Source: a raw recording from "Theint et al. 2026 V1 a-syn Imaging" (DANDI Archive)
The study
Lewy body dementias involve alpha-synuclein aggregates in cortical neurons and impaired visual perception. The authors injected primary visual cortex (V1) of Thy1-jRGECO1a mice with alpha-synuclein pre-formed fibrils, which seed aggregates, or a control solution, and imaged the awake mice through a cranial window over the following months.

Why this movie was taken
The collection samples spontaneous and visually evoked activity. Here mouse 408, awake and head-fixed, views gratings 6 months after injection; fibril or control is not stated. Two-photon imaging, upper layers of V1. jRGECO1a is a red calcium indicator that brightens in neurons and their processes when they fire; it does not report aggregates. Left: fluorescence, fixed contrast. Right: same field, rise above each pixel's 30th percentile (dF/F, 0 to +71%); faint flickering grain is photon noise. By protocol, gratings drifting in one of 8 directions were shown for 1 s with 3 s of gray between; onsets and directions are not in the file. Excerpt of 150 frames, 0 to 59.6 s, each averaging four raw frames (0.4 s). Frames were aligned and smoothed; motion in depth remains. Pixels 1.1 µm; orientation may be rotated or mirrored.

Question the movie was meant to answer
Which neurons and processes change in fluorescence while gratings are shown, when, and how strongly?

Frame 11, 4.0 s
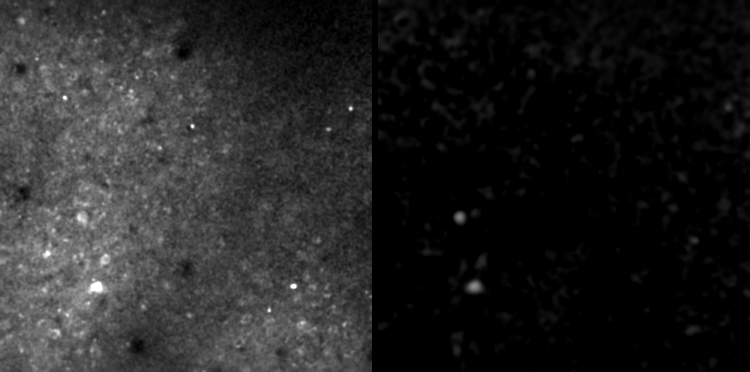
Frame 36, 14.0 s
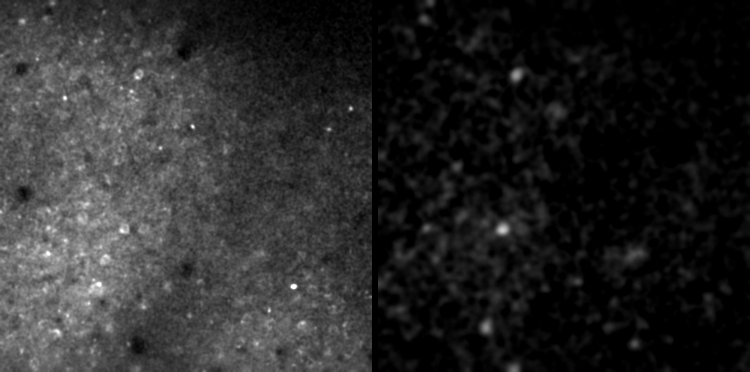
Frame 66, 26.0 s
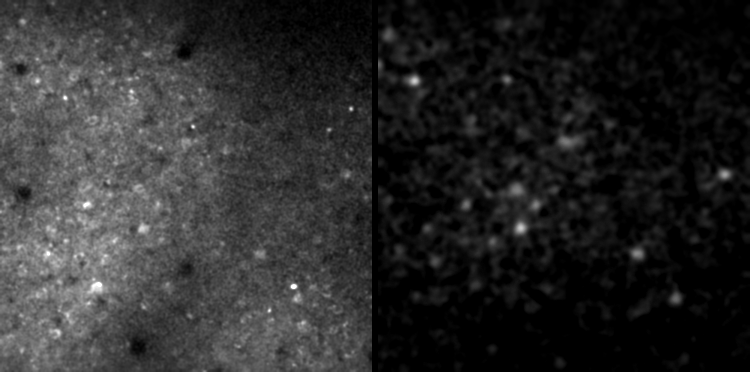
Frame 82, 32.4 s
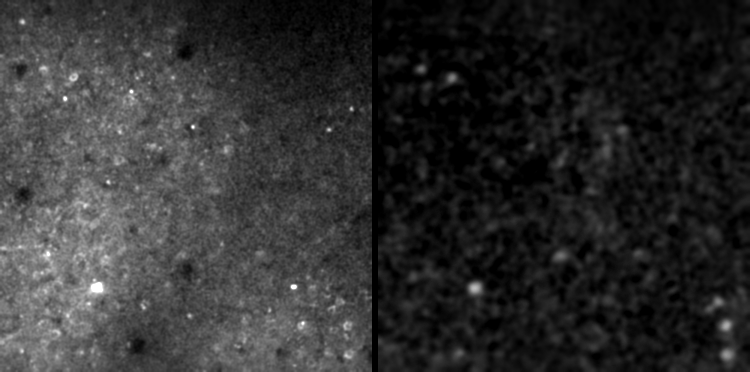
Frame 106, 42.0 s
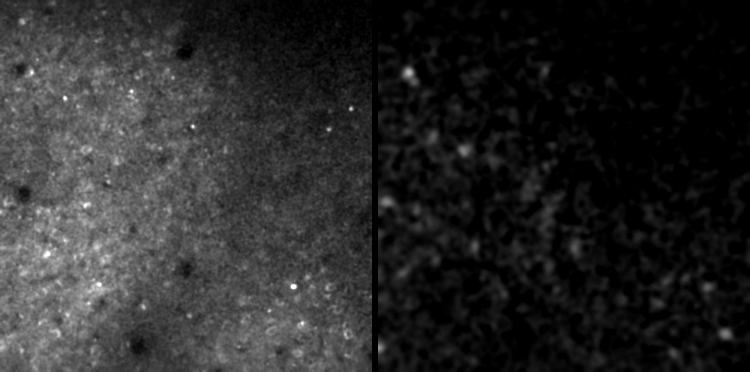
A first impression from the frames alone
One neuron fires out of phase with the population, mostly as the surrounding network goes silent. Seen: it brightens near 4, 12.4, 19.6, 24-25.6, 28, 32.4, 35.6, 44.4 and 56.4 s. Apart from the long 24-25.6 s event and a weaker one near 46 s, these fall within about 0.4 s of multiples of 4 s. Most population rises start about 2 s into the same cycle. In the kymograph it often stands alone in or beside dark bands. It also skips cycles (near 8, 40, 48 and 52 s). Inference: it may be an offset-responsive, suppressed-by-contrast or disinhibited cell whose response depends on direction. Subtracting a field-wide dimming could not create these peaks, because it also brightens in raw fluorescence.

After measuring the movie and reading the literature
Some visual neurons fire late in the cycle
In one mouse shown a moving pattern about every four seconds, one bright nerve cell and 11 of the other 85 rhythm-locked cells brightened roughly 1.5 to 2 seconds after most of their neighbours, but whether the end of the pattern caused this could not be tested.

The decisive test cannot be run: grating onsets, directions, running and pupil are not in the file. What follows is a timing observation; its cause is untested.

The bright soma (x 97, y 286) really brightens, in raw frames and traces, at the listed times and near 15.6 s. Its trace locks to 4 s (vector strength 0.40, cycle-shift p = 1.5e-5, both halves agreeing). On its 14 onsets alone the evidence is weaker: 10 of 14 fall in phase 3.2-0.4 s, interval-shuffle p = 0.009, modest for a cell picked by eye. The field average also locks at 4.0 s, the protocol's interval, and in the spontaneous movie 3 of 149 cells lock, as expected by chance. The rhythm is therefore probably the stimulus.

Two parts of the first reading fail. It is not one neuron: 12 of 86 locked cells lag the main phase by 0.9-1.9 s, against 72 near it and 2 elsewhere. Of 32 cells late in odd cycles, 17 are late in even ones, versus 15 of 171 others. And it is not shown to fire as the network goes silent: 6 of 9 larger events start at or above average population activity, 5 of 9 peak below it, and neither mean differs from circular-shift chance (p = 0.39, 0.18).

A late or offset response is the simplest reading. The target's half-rise is 1.5 s after the early group's and the late group's 2.0 s after, longer than the 1 s grating. If the common rise is grating onset (inferred), the target rises about 0.5 s or more after offset. Published indicator decay, below 0.2 s, is too fast to explain this. Suppression by contrast, behaviour and the opposite stimulus assignment remain open.

Processing could not easily have made it. Four-frame averaging blurs time by 0.4 s, less than the lag; residual shifts and stable puncta do not follow the cell; the target keeps its phase at any neuropil coefficient, and a dark-corner signal at the same phase is far too small. Group size does depend on subtraction: 7 of the 12 stay late without it. The excerpt holds 15 cycles of one session, which limits everything.

Against generality, 0 of 4 other grating movies show a distinct group at this lag, and the cell was not found in the mouse's other movies.

The nearest opened paper, Funayama 2015 (PMC4537103), reports early and delayed (0.4-2 s) responses to flashed gratings in awake mouse V1. What remains new is one example with longer, drifting gratings. The source paper could not be opened, and treatment is not stated, so nothing follows about alpha-synuclein.

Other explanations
1. Suppressed-by-contrast or disinhibited cell, about 13%. For: lowest at phase 1.2-2.8 s, across inferred onset. Against: brief bursts at one phase, not sustained activity in gray; skips cycles.
2. Behaviour locked to the cycle (running, whisking, pupil), about 12%: no data, not excluded.
3. Opposite stimulus assignment (field dip at 0.8-1.6 s is the grating), about 6%: not excluded by the file. Against: most locked cells rise together near 2 s.
4. Chance rhythm in a selected cell, about 5%. For: onset-only p = 0.009. Against: trace-level p = 1.5e-5, both halves agree, control at chance.
5. Neuropil subtraction, about 2% for the target, which keeps its phase (lag 1.07-1.43 s) at coefficients 0 to 1. It does affect group size: 7, 8, 11, 12 and 15 late cells at 0, 0.3, 0.5, 0.7 and 1, and the unsubtracted late group has a smaller second bump at the early phase.
6. Motion, focus or light leak, about 2%. Shift sd 0.18 px and |r| <= 0.09; six stable puncta |r| <= 0.08; sharpness r = -0.27. The dark corner does peak at the target's phase, but by about 6 raw counts against 46 for the target after subtracting its surround.

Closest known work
PMC4537103 (Funayama 2015; passages opened) is nearest. Same: awake mouse V1 layer 2/3, grating flashes evoke an early (0-0.3 s) and a delayed (0.4-2 s) response; calcium imaging also classified cells as early or late. Differs: 17-50 ms flashes, not gratings drifting 1 s; late-spiking cells outnumbered early ones there, here 12 of 86 locked cells. Left as new: only an example with 1 s drifting gratings and jRGECO1a, in one clip.
PMC6181368 (passages opened): Thy1-jRGECO1a V1 responses to drifting gratings and fast decay; no late cells in passages seen.
PMC12369306 (abstract only): rebound in V1 pyramidal cells after optogenetic drive of interneurons; a possible mechanism, not a visual test.
PMC7092962 (opened): depth dependence of grating responses; no match for offset terms.
PMC8643497 (passages opened): cortical calcium imaging after striatal fibril seeding; no grating responses in passages seen.

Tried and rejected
- Repeated 8-direction order, to test tuning without a log: lag-8 cycle correlation -0.10, within other lags (-0.21 to 0.11). Tuning untested.
- Population silence around events: not beyond circular-shift chance.
- Lagged correlation with the population: not significant by circular shift.
- Onset-only interval shuffle: p = 0.009, uniform times p = 0.012.
- Motion, puncta, sharpness; vessel lumens (slope 0.31-0.42 against surround) and dark corner: too small to make the signal.
- Same cell in the mouse's other movies: no match.
- Searches for grating offset responses in mouse V1: no closer paper.
- Corrected from my first draft: 6 of 9 events, not 7, start with population z near or above 0.2; two of 14 cells first called late actually led or sat elsewhere, leaving 12.

